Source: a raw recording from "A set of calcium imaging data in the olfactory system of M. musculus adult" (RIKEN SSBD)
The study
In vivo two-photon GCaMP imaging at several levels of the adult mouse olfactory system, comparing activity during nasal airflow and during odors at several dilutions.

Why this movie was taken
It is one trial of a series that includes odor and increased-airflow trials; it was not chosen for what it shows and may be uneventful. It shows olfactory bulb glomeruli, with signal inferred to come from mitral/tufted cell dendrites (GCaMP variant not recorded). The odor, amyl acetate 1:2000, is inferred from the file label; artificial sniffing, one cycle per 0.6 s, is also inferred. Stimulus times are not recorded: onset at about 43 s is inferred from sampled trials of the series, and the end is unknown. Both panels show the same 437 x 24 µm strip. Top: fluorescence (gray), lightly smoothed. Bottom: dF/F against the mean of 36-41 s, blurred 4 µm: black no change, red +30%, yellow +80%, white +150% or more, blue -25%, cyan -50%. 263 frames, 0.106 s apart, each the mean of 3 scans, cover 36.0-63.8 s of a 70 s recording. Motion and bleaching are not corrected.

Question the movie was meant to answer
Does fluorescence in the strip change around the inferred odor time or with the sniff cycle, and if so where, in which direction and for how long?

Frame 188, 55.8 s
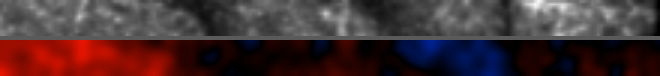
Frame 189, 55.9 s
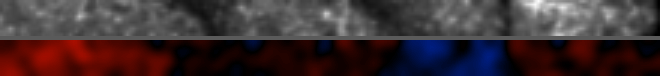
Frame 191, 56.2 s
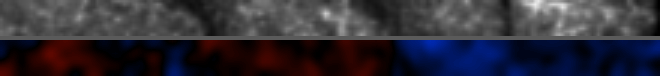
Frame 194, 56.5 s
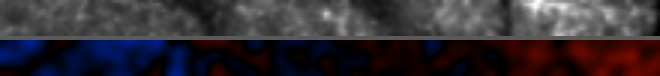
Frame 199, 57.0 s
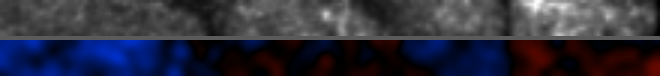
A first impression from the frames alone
The collapse and the undershoot look like one exponential, so the lowered floor may have formed during the odor. The notes treat the low after 56.5 s as something that develops after odor. Their values are about 40, 20, 13, 8, 3, -5 and -10% at 55.6, 55.8, 55.9, 56.0, 56.15, 56.5 and 57.0 s. Measured from the later steady level of -13%, these lie close to one decay with a time constant of roughly 0.4-0.5 s, without a pause at the old baseline or a second slower phase. In that case the tufts relax straight to a floor that was already lowered while odor drive hid it. That favors loss of tonic airflow or spontaneous drive through adapted axons, or presynaptic inhibition set up during odor. It argues against an afterhyperpolarisation or inhibition that grows after offset. A hidden axial shift or bleaching during the response would give the same shape. The exponential reading is inference from rounded values.

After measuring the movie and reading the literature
Glomerulus falls below baseline in one smooth decay
After odor ends, one smell-processing unit loses its glow in a single smooth decay to about 13% below its starting level, but that shape cannot show whether the lower level was already set during the odor or began as it stopped.

This concerns one glomerulus, one odor offset and one airflow offset. The test that would decide the first reader's idea, odor pulses of different lengths or brief odor gaps, is not in the dataset, and there is no calcium-insensitive label.

During odor, the dim-end glomerulus brightens, sags and pulses with each artificial sniff. When odor stops it drops through its old resting level. From 55.52 s a single exponential fits: time constant 0.45 s (0.42-0.47), floor -12.6% (-12.9 to -12.2). A second exponential adds no more than chance (p = 0.56). The trace crosses baseline at the predicted speed; halts of 0.2 s or more fit clearly worse, one of 0.1 s only slightly. So the observation is right. Against it, residuals are correlated, an adjusted BIC mildly favours complex fits, and time constants vary across the glomerulus (0.37-0.51 s). Averaging three scans per frame does not create the shape; averaging over space could hide a small second component.

The step to 'the floor formed during odor' does not follow from the shape. In simulation, a floor lowered early in the odor and one switched at offset gave identical traces, and a 0.25 s delay fitted slightly better. Undershoots growing over 1.2 s or more, or delayed 0.5 s or more, were rejected in both movies among the forms tested (p = 0.007-0.02). One growing over 0.8 s from offset was not (p = 0.21 and 0.58). The lower drive was therefore in place, or arriving, within about half a second of offset.

On mechanism, evidence is suggestive only. After airflow the glomerulus reaches a similar floor (-12.2%), although its late response was +9% against +64%. That is mild evidence against an afterhyperpolarisation scaled to recent activity, but the airflow movie also drifts before the stimulus, and D and the gap dim there by 7% and 13%. After odor its sniff modulation falls from about 0.03 to 0.01 while a neighbour keeps 0.05; after airflow it falls only partly. Adapted axons or local inhibition fit, but neither was tested, and nerve block in rats did not change bulb spontaneous firing.

Artefact remains at about 10%. The glomerulus does not move by more than 0.15 pixel sideways and is flat before and after odor. Its fine pattern changes more than its neighbours', which active processes dimming most would give, but so could a small focus change.

The nearest paper opened reports lasting depression of glomerular odor responses, attributed to the periphery, not a lowered resting level. The source paper was not found.

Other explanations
1. Floor set during the stimulus (first reader), by adapted axons or presynaptic inhibition. For: fits; response sags 0.05 dF/F per s. Against: decay shape cannot separate it from rival 2. About 43%.
2. Undershoot starting at or within about 0.5 s of offset (fast inhibition, afterhyperpolarisation, removed drive). For: fits equally well, slightly better with a 0.25 s lag. Against: its size does not follow the level just before offset, +0.64 against +0.09, unless saturating or set by the earlier peak. About 37%.
3. Undershoot growing with a constant of 1.2 s or more, or starting 0.5 s or more after offset. Against: p = 0.007 for those tested in odor, though at zero lag and 1.2 s RSS is only about 25% worse. About 5%.
4. Global loss of airflow. Against: D keeps its sniff modulation and B rises. About 3%.
5. Hidden axial shift or bleaching. For: pattern correlation of A in equal windows falls from 0.987 (pre-pre) to 0.900 (pre-post), more than other glomeruli; no reference label; D and the gap fall 7% and 13% after airflow. Against: A itself moves at most 0.05 px after odor and 0.15 px after airflow; flat before and after odor; loss of sniff modulation; a pattern change is also expected if active processes dim most (drop correlates 0.67 with odor rise). About 10%.
6. Display scaling. Against: both panels give tau 0.45 s. About 2%; affects only size.

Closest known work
Nearest opened: PMC4585128 (passages): GCaMP2 mitral/tufted glomeruli in anesthetized mice; 30 s of odor lowers later test responses to about 70% at 1 min, attributed to adapted sensory neurons. Same: lasting depression in the same compartment. Differs: test responses, not resting level. Left as new: only the single-decay description of one glomerulus's fall below baseline and its similar floor after airflow.
PMC3166066 (passages): blocking the rat olfactory nerve did not change bulb unit spontaneous firing; speaks against the adapted-axon cause.
PMC6597857 (passages): artificial inhalation, GCaMP6f; 9.5% of superficial tufted cells and no mitral cells respond to clean air; no post-odor floor in the passages read.
PMC8369031 (passages): adaptation review; only reference entries were returned, including tonic and activity-dependent presynaptic inhibition (Pirez and Wachowiak 2008, not opened).
PMC11908152, PMC8127944 (passages): mitral/tufted glomerular responses; no post-odor undershoot decay in what was read.

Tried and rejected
Two-exponential fit: no gain beyond chance. Delayed or slow undershoot with bootstrap in both movies: slow forms rejected, fast forms not. Frame averaging: simulating a 0.106 s boxcar leaves tau at 0.447 s, so it does not create the shape; spatial averaging over A mixes local taus of 0.37-0.51 s and could hide a small second component. The excerpt ends at 63.8 s, so recovery and the requested fit to 70 s were impossible. Lateral drift of A itself: at most 0.15 px. Linear pre-trend, odor movie: only -0.010. One shift test crashed and was rerun (then 14).

